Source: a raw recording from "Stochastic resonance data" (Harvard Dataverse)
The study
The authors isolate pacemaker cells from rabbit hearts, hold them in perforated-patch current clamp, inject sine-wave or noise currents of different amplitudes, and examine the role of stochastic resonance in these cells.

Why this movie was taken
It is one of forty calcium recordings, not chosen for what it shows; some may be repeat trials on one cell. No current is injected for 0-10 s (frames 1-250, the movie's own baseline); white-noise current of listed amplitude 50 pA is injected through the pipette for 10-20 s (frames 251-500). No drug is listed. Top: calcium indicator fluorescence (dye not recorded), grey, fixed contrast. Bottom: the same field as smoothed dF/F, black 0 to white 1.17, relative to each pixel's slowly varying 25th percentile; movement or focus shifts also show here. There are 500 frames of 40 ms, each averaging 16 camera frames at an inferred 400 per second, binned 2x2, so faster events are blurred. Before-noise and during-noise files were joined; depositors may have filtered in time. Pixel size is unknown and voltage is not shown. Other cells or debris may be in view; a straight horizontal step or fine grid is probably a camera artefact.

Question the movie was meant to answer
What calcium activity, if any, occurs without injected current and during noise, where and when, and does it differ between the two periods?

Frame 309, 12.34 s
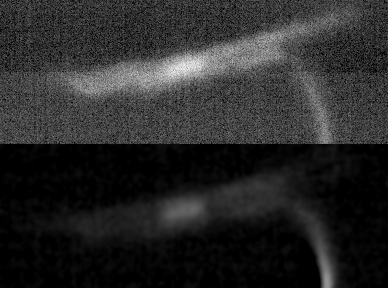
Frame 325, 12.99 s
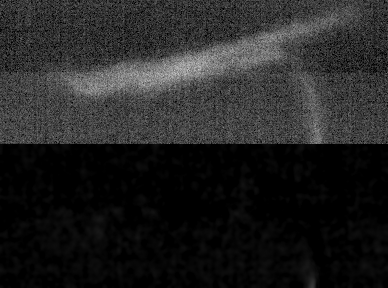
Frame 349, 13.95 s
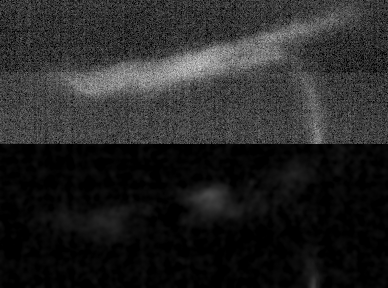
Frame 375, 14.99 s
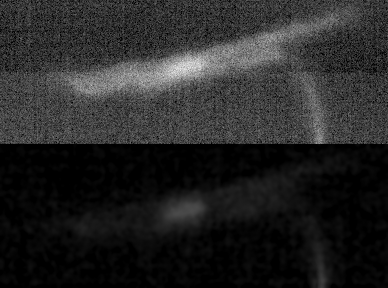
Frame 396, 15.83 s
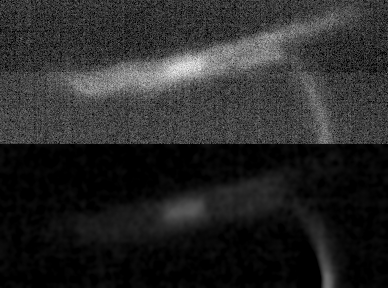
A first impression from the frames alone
Faint end-to-end calcium rises that abort, noted only during noise current. Seen: at about 11.74-11.86 s and 19.80-19.96 s calcium rises faintly along the whole cell almost together, then returns to flat without becoming a beat. The notes record no equivalent cell-wide failure at baseline; the one recorded early failure there (6.69 s) is a local focus. Known: a subthreshold depolarization can open some L- or T-type channels along a whole membrane, whereas spontaneous ryanodine receptor release normally starts at one or a few sites. Inference: these may be the calcium signature of noise-driven depolarizations that did not reach an action potential, which is the kind of event a stochastic resonance study looks for. There are only two events, both weak, one near the end of the record, and both have patchy foci, so spreading local release remains possible.

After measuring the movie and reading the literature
Brief cell-wide calcium rises without beats during noise
While random current was injected into one heart pacemaker cell, calcium twice rose briefly along the whole cell and died away without a full beat, which did not happen in that form in the ten seconds before; the timing suggests, but does not prove, that the current set these rises off.

The test that would settle the cause, voltage and current at the moments of the rises, could not be run here; what follows is calcium only.

A sinoatrial cell prepares each beat with scattered local calcium releases, followed by an action potential that fills the cell with calcium. The baseline of recording 604 looks like that: travelling foci (frames 8-14) or slow mosaics (frames 114-121) lead into beats.

In 2 of 12 noise-period cycles, and in 0 of 9 baseline cycles, something else is seen. At frames 294-296 and 495-498 calcium rises in 20 of 20 segments, peaks within two frames at 5.4% and 7.6% of a beat (17 and 24 noise SD) and falls fully back. Background and position are steady, and the events are present in the unsmoothed raw panel, so smoothing, display or movement did not make them. Averaging 16 camera frames into 40 ms could, however, make a fast spread look simultaneous. The observation is confirmed. The contrast with baseline is one of form: a broad, faint, slow and partly reversing rise also occurs at 4.7 s, and 2 v 0 is not significant alone.

Other recordings help in part. Reversing rises of any extent number 0 at baseline and 3 to 10 during noise over five beating recordings; relaxing a reversal rule chosen after the fact makes this 1 v 8 at one threshold. Many are partly local. Strong rises with a cell-wide component recur in 603, probably the same cell, and in 588, a different and nearly silent cell. Recording 614 has none.

Timing gives the best hint of cause. Rises in 604 and 588 correlate 0.49 at one frame lag during noise and 0.03 at baseline. Eight to 10 of 12 beats in 604 have a partner in 588, as do both aborted rises at three of four thresholds. A shared stored noise waveform would explain this, but that is inference. Against it, 603 is locked to neither, the aborted rises alone match only at p 0.09-0.41, one baseline pair gave a false positive, and the test was unplanned.

I favour a depolarization driven by the current that fell short of a full beat (75%): subthreshold 50%, stunted action potential 25%. Spatial patterns did not discriminate. Channels and store release are untested.

The source paper, the nearest known work that I opened, reports noise-amplified, synchronized subthreshold calcium in dormant cells and in a model. What is left as new is small: two such events between the beats of one firing cell, and a possible time-lock between two recordings.

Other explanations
1. Stunted action potential (25%, still current-driven): noise-period beats come as early as 15 frames after the previous one, and the frame-467 beat at 15 frames reached 1.55 dF/F, so 0.10-0.14 at 12-13 frames would need a steep fall. Not excluded.
2. Nearly simultaneous local releases or spread from a focus (15%): for - weak patches, CV above most noise-period upstrokes, a broad faint baseline rise at frames 114-121, local waves in the 603 event. Against - one-to-two-frame onset everywhere; baseline foci travel or build over 5-7 frames. 40 ms averaging could hide a fast spread.
3. Chance, current irrelevant (8%): 2 v 0 is weak; pooled 0 v 8 argues against it, but movies are not all independent cells and pooled events are partly local.
4. Light, motion, focus or display artefact (2%): flat background and no shift; seen in the unsmoothed raw panel, not only in dF/F.

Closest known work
Nearest, opened: PMC13174630 - same dataset and mechanism, noise-amplified and synchronized subthreshold Vm-Ca signals, but in dormant cells before the first AP. Left as new: the rises between beats of a firing cell (2 clear events in one recording) and a possible locking across two recordings. The silent cell 588 behaves as that paper describes for dormant cells and is not new.
PMC8063038 (opened, passages): guinea-pig dormant cells under beta-stimulation, growing synchronized LCRs and small APs; no injected noise.
PMC9059386 (not opened, abstract opening): biological noise in pacemaking. PMC5834212 (not opened, abstract): identical frozen noise in thalamic neurons. PMC6402562 (could not be opened).

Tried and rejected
- Lighting, motion: negative.
- Spatial likeness to beat upstrokes v local release: inconclusive and partly against; event 295 correlates -0.1 to 0.7 with upstrokes, event 496 -0.75 to 0.56, the two events only 0.28 with each other, and 295 also 0.58 with the baseline ramp at 119.
- 20th-percentile detector at 4 SD: 1 baseline event (frame 120) v 5 noise in 604. The 50% reversal rule in the pooled count was chosen after seeing that the baseline rise reversed 43%; without it the count at the 1.5% threshold is 1 v 8 (a check list), not 0 v 8.
- 603-604 and other pairs: no locking, see best explanation.
- 613: poor-baseline segments. 588: smoothed dF/F panel only, bright object masked, rate 100/s inferred.
- Checks failed. Voltage and 400 frames/s data not available.

